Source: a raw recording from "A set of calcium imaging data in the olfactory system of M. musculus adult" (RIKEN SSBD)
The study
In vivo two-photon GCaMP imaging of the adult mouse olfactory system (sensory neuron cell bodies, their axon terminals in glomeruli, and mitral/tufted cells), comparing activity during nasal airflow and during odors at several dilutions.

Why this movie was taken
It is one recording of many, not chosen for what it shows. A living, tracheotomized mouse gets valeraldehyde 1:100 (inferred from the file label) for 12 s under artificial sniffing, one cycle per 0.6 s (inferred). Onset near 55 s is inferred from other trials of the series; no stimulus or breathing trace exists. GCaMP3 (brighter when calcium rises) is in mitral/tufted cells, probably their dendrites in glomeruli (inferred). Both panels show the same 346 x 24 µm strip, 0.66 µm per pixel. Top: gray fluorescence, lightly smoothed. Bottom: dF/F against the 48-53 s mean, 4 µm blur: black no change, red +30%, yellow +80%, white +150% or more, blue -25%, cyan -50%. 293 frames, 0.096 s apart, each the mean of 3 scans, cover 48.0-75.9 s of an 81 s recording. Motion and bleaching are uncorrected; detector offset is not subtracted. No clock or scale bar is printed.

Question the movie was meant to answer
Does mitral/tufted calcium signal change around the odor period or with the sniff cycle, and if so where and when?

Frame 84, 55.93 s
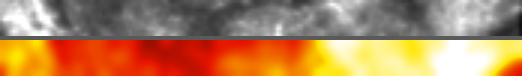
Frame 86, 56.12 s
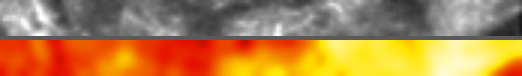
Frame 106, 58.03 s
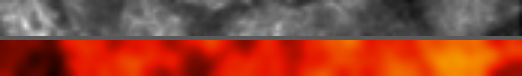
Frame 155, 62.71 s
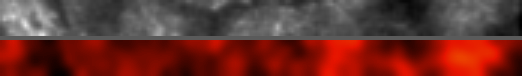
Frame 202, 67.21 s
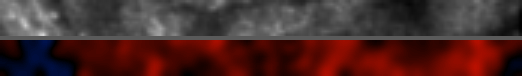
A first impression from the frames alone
During odor, the intermediate neuropil alternates with the tuft instead of following it as a weaker copy. Frames: at 58.03 s the tuft is near its trough while the middle neuropil is raised. At 58.32 and 60.71 s the tuft is high and the middle is low. At 67.11 s the tuft is below baseline while the middle is still up. The notes put the lag at 0.25-0.3 s, close to half of the 0.6 s cycle, and it persists as amplitudes fall. Light spill or field-wide movement should be in phase, so they explain this poorly. Inference: the middle dendrites may receive later sensory input (weaker receptor affinity, airflow drive), or they may be inhibited by periglomerular/short-axon cells when the strong glomeruli fire and rise when that inhibition ends. Phase-locked inhibition between glomeruli would be the more interesting case.

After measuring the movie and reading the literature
Weakly driven glomeruli peak later in each sniff
While a mouse smells valeraldehyde, weakly responding patches in one strip of its olfactory bulb brighten about a third of a sniff after the strong ones in all four recordings; late excitation fits better than being switched off by the strong patches, but the cause was not tested.

The decisive experiments, imaging sensory axons here and blocking GABA, cannot be run on these files, so what follows concerns timing; cause is inference.

The first reader saw the weakly responding middle of the strip brighten when the tuft dims. That is real. Over 68 odor sniffs in four recordings of this field, the middle peaks 181-211 ms after the tuft, within 100-300 ms in at least 66 of 68 sniffs. This is about one third of a 0.6 s cycle, not the near half cycle claimed, although removing an assumed 5-10% light spill lengthens it to 203-256 ms. The tuft-middle correlation is positive before odor and negative during it in four of four recordings. Sniff-locked image movement is about 0.03 pixel or less. Blur, spill and scan averaging would shrink or smooth the lag, not create it.

Artificial sniffing continues before and after odor, so clean air is an internal control. There the middle and the right-hand region move nearly together (within 45 ms); in odor the middle trails by 153-189 ms, with separate confidence intervals in 12 of 12 region-recordings. The tuft already leads the middle in clean air, and odor clearly lengthens that lead in only 8 of 12 against pre and 9 of 12 against post. On an extrapolated sniff clock, the right-hand region advances 87-120 ms (8 of 8) while the middle moves 28-72 ms later (12 of 12).

Two facts speak against inhibition by the visible strong regions as the main cause. On the first odor sniff the middle's half-rise already trails the tuft by 120-145 ms and the right-hand region by 56-104 ms (12 of 12). Later, the middle starts falling 118-148 ms before the tuft rises and 131-158 ms before the right-hand region does (12 of 12). Late excitation decaying between sniffs fits both; lower receptor affinity or airflow drive would be its source.

Against this reading: an inverted copy fits the waveform as well as a delayed one, often slightly better, and the odor-added rhythm is nearly antiphase with the tuft. Tuft and middle swing sizes co-vary, though so do regions in phase with each other. A first-sniff dip smaller than about 0.1 would be hidden by noise. Inhibition from earlier glomeruli outside the strip, or persisting from the previous sniff, remains possible.

Glomerulus-specific latencies are established. Nearest is Moran et al. 2021 (PMC8059884): a 127 ms spread of glutamate input latency with matching calcium timing. What is left is the odor-related split of regions sharing a clean-air phase, at one site. The probable source, Iwata et al. 2017, could not be opened and may plot it. Generality across animals and odors is untested.

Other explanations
1. Phase-locked inhibition by strong glomeruli, visible or outside the strip, as the main cause: about 18%. For: odor-added component nearly antiphase and inverted-copy fit as good or better; middle moves later in odor (12 of 12); tuft swing size predicts middle swing size after detrending and removal of the trial mean (rho 0.31-0.45, 68 cycles). Against: delay already on the first odor sniff (12 of 12); the middle falls before the visible strong regions rise (12 of 12); G2-G3 and R1-R2 swing sizes co-vary too (rho 0.48, 0.63), so shared sniff strength suffices.

2. Late excitation further delayed or trimmed by inhibition: plausible, not separable here; included as the untested part of the main explanation.

3. Mitral versus tufted (or deep versus superficial) dendrites: about 6%. For: tufted and mitral cells lock to different phases (PMC7378796). Against: phase follows sharp-edged patches, but cell types are not labelled, so this is not tested.

4. Movement, focus, spill or display scaling: about 4%. Against: sniff-locked shift at most about 0.03 px; spill subtraction lengthens the lag; no negative correlation before odor in 4 of 4; color and gray panels agree. Axial movement cannot be measured directly.

5. Slower calcium or indicator decay in the middle: about 2%. Could broaden the peak but not delay the first half-rise (inference).

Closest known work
NEAREST: PMC8059884 (opened), Moran et al. 2021. Same: inhalation-linked signals on mitral/tufted dendrites differ in latency between glomeruli (range 127 ms in awake mice), visible in single trials and repeated over sniffs; glutamate and calcium timing match, so input explains most of it. Differs: glutamate imaging; no comparison with clean-air phase in the passages read. Left as new: at one site, opposite odor-related shifts of glomeruli that share a clean-air phase.

PMC8578712 (opened). GABA-B block raises gain without changing inhalation-linked timing of glutamate drive. Differs: GABA-A block and inter-glomerular calcium phase not covered in the passages read.

PMC6597857 (opened), Short and Wachowiak 2019. Artificial inhalation and two-photon calcium imaging; wide latency range in mitral/tufted cells, attributed to sensory diversity enhanced by feedforward inhibition. Differs: slow inhalation, mostly cell bodies.

PMC12236928 (opened, a check, preprint). Early glomeruli excite their output cells; cells of later glomeruli are often inhibited. Differs: identified cells, optogenetic probing. Supports the inhibitory rival.

PMC7378796 (opened). Glomeruli and output cells lock to different sniff phases. Differs: no odor-driven phase split in the passages read.

PMC3610170, PMC13116878, PMC10957668: opened, background only. Iwata et al. 2017 not available to open.

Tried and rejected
Half-cycle antiphase: measured 181-211 ms; reaches about 250 ms only if 10% spill is assumed, so not firmly rejected. Motion: at most about 0.03 px locked to sniff in odor. Inverted against delayed copy: undecided. Swing-size coupling as evidence of inhibition: positive but not specific. Absence of a dip before the first rise: weak test, noise too high. Post-odor tuft phase: amplitude 0.01-0.02, unreliable, and in the main movie the post-odor lag (166-183 ms) does not differ clearly from odor. Inhibition weakening with distance from the tuft: a plateau, no smooth gradient. Clock error: assumed frequency changes single-epoch shifts by up to about 40 ms but the pre/post mean by 3 ms or less.

